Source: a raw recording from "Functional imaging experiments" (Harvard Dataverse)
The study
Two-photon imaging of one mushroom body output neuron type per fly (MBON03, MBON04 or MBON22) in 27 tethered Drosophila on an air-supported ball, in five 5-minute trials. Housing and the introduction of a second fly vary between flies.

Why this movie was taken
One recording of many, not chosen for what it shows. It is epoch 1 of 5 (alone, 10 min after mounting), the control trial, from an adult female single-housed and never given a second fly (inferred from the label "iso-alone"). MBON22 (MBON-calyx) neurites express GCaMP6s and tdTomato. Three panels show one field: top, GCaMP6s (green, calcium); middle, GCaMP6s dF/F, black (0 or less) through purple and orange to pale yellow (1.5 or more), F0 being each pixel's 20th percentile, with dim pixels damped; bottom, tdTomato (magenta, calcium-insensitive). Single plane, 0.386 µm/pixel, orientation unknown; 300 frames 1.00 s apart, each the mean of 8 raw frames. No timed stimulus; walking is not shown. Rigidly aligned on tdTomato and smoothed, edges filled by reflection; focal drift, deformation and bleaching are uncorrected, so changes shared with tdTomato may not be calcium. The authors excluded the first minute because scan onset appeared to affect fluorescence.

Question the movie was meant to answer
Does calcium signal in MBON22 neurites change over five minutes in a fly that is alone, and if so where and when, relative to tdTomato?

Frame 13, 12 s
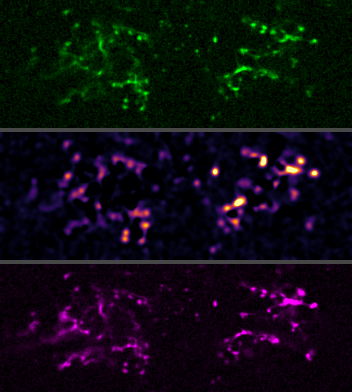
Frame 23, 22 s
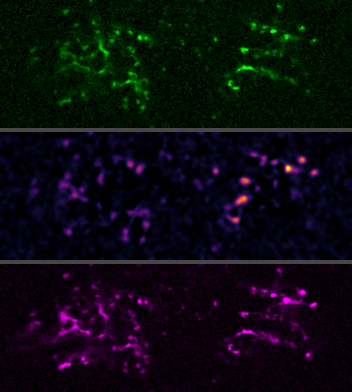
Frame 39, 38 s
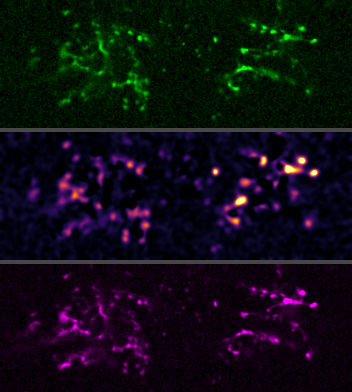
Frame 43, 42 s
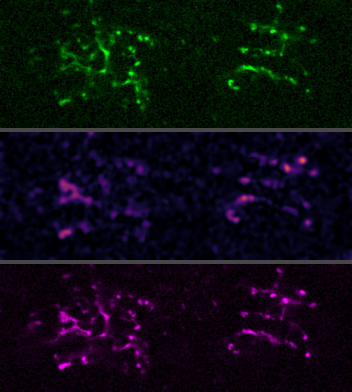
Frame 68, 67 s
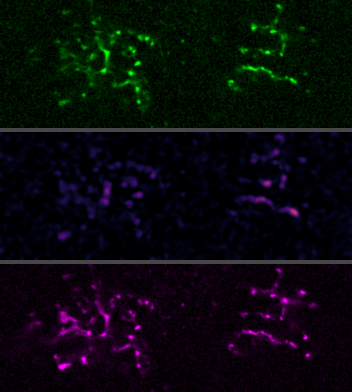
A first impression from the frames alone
Repeated excursions to a similar plane act as a natural control: the thick branch is very bright in two and nearly silent in two. Seen: at 12, 38, 128-129 and 255 s the hook, isolated bead and strong thick branch appear in tdTomato, so the plane is similar each time. In dF/F the thick branch is near the top of the scale at 12 and 38 s and barely elevated at 128-129 and 255 s. The hook and the long neurite's inner end stay bright in all four. Motion alone should brighten them together, so this is strong evidence that the thick branch's calcium differs between visits. Both bright visits fall in the excluded first minute, so slow drift or a scan-onset effect could contribute.

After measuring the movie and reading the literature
Some fly brain branches slowly brighten and dim
In one fly left alone, one set of nerve branches on both sides of the image rises and falls in calcium together, in irregular bouts lasting from seconds to about 50 s, while neighbouring branches carrying the same labels change little; the branch picked out by the first reader was seen at different points of this cycle.

Two things could not be tested: which cell carries the signal, and what the fly was doing. Everything below is one fly, five recordings.

The first reader's observation holds, and so does the reading that calcium differs. The inner thick branch has GCaMP of 0.44 and 0.55 at 12 and 38 s and 0.17-0.19 at 128, 129 and 255 s, with tdTomato dropping only from 0.71-0.74 to 0.61-0.66. The planes are similar, not identical, and the outer part of the branch does lose tdTomato. So I compared each of the three low frames with later frames alike in tdTomato but high on the opposite side of the image: 3 of 3 have about half the GCaMP and unchanged inner-branch tdTomato. The 12 s frame was on the way up, not at a peak.

These visits are samples of a wider, slower fluctuation. The neurites fall into two classes by GCaMP/tdTomato ratio, with a sharp boundary. Low-ratio neurites, including the thick branch on the right and the fan on the left, rise and fall together with a left-right correlation of 0.97 and no lag at 1 s. With own tdTomato and slow trend removed, 10 of 10 low-ratio components follow the opposite side, against 5 of 26 high-ratio ones; over five epochs, 43 of 43 against 21 of 109. Swings weaken by two hours. Bouts recur long after the first minute, so scan onset and bleaching are not the cause.

Some measurements go the other way. Low-class tdTomato rises 10-21% in high states in epochs 1 and 2, far less than GCaMP's 86-123%. Background green light follows the state weakly before subtraction, and some high-ratio components follow it weakly, most in epoch 2. These point to minor depth change or spread light, or a faint shared signal.

Low calcium goes with more brain motion in 4 of 5 epochs. A resting-state signal is a natural inference, but walking is not shown, and the relation is absent in epoch 5.

MBON22 has one cell per hemisphere with bilateral terminals (PMC4273437), which could give synchrony. The sharp ratio boundary slightly favours a second labelled cell type. The nearest opened work, PMC10168698, reports serotonergic neurons inhibited during walk; new here is a bilateral signal confined to one of two neurite sets in this field. The source paper was not found. If one mask pools both sets, it would mix two time courses; whether it does is unknown.

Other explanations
1. Different plane or section of the thick branch. For: planes not identical, outer-branch R falls, some R clipped, low-class R rises 10-21% with the state. Against: 3 of 3 matched frames; opposite-side prediction with own R removed. As main cause 0.04.

2. Scan onset or bleaching. For: both bright visits are in the first minute; G/R of the high class climbs slowly. Against: reversible later bouts and a low start. 0.02.

3. Motion artefact. For: low class correlates with brain motion in 4 of 5 epochs. Against: the high class does not in epochs 1-3 (r 0.03, 0.07, 0.01); it does weakly in epoch 4 (-0.10) and more in epoch 5 (-0.36), where the low class does not. 0.03.

4. Additive green background, to which low-GCaMP pixels would be most sensitive. For: the background median itself correlates with the state in epochs 1-3 (0.40, 0.49, 0.32), so some spread light exists. Against: after its subtraction background dG is -0.001 and high-class dG 0.007, against 0.058 in the low class. 0.02.

5. Off-target cell type (identity). For: sharp, bimodal, roughly fourfold ratio boundary and distinct dynamics. Against: nothing decisive; driver expression not examined. 0.55.

6. Another compartment of MBON22 (identity). For: neurites seem to touch. Against: sharp boundary, little shared signal. 0.35.

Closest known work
PMC10168698 (passages opened), nearest: walking raises activity in most neuron classes, while serotonergic neurons in some areas are inhibited. Same: spontaneous, behaviour-linked activity in tethered flies, including a walk-suppressed class. New here: a bilateral, slowly varying signal confined to one of two neurite sets in an MBON22-labelled field, in a lone fly; no MBON22 result was in the passages read.

PMC4273437 (passages opened): MBON-calyx/MB-CP1, one per hemisphere, dendrites in calyx, pedunculus and lateral horn, terminals bilateral in crepine. Gives a possible route to bilateral synchrony; no calcium in those passages.

PMC4273436 (passages opened): sleep screen of MBON drivers; the MB242A (MBON-calyx) effect was not replicated with the dTrpA1 effector. Behaviour, not imaging.

PMC10945696 (start opened): driver lines; off-target expression varies with reporter. Supports rival 5 only in general.

PMC7909955 (passages opened): connectome, little on MBON22 found.

PMC6395010 (abstract only): brain activity rises globally with walking.

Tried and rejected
- First thick-branch box (rows 35-48) diluted the branch; a "core" box (rows 40-46) missed it and gave a null. Redrawn from the image at rows 34-41.
- Fixed period: leading peaks in epochs 1-3 are 60, 60 and 38 s, each under a quarter of power. Irregular bouts, not an oscillator.
- Lead or lag between sides: zero at 1 s sampling; shorter lags cannot be seen.
- Whole-field motion proxy replaced by a medial-only one; same result.
- Principal components as a plane coordinate: inconsistent signs among epochs.
- Projection and averaging: each frame is one plane and the mean of 8 raw frames. A frame can blend two depths, but both channels blend alike, and bouts last many frames. Alignment and smoothing act on both channels. Clipping at display affects bright tdTomato only slightly. The 20th-percentile F0 exaggerates the middle panel but was not used.
- Could not be run: joint behaviour, other flies, single-cell labelling, driver expression.
- PMC4273456 was unrelated.

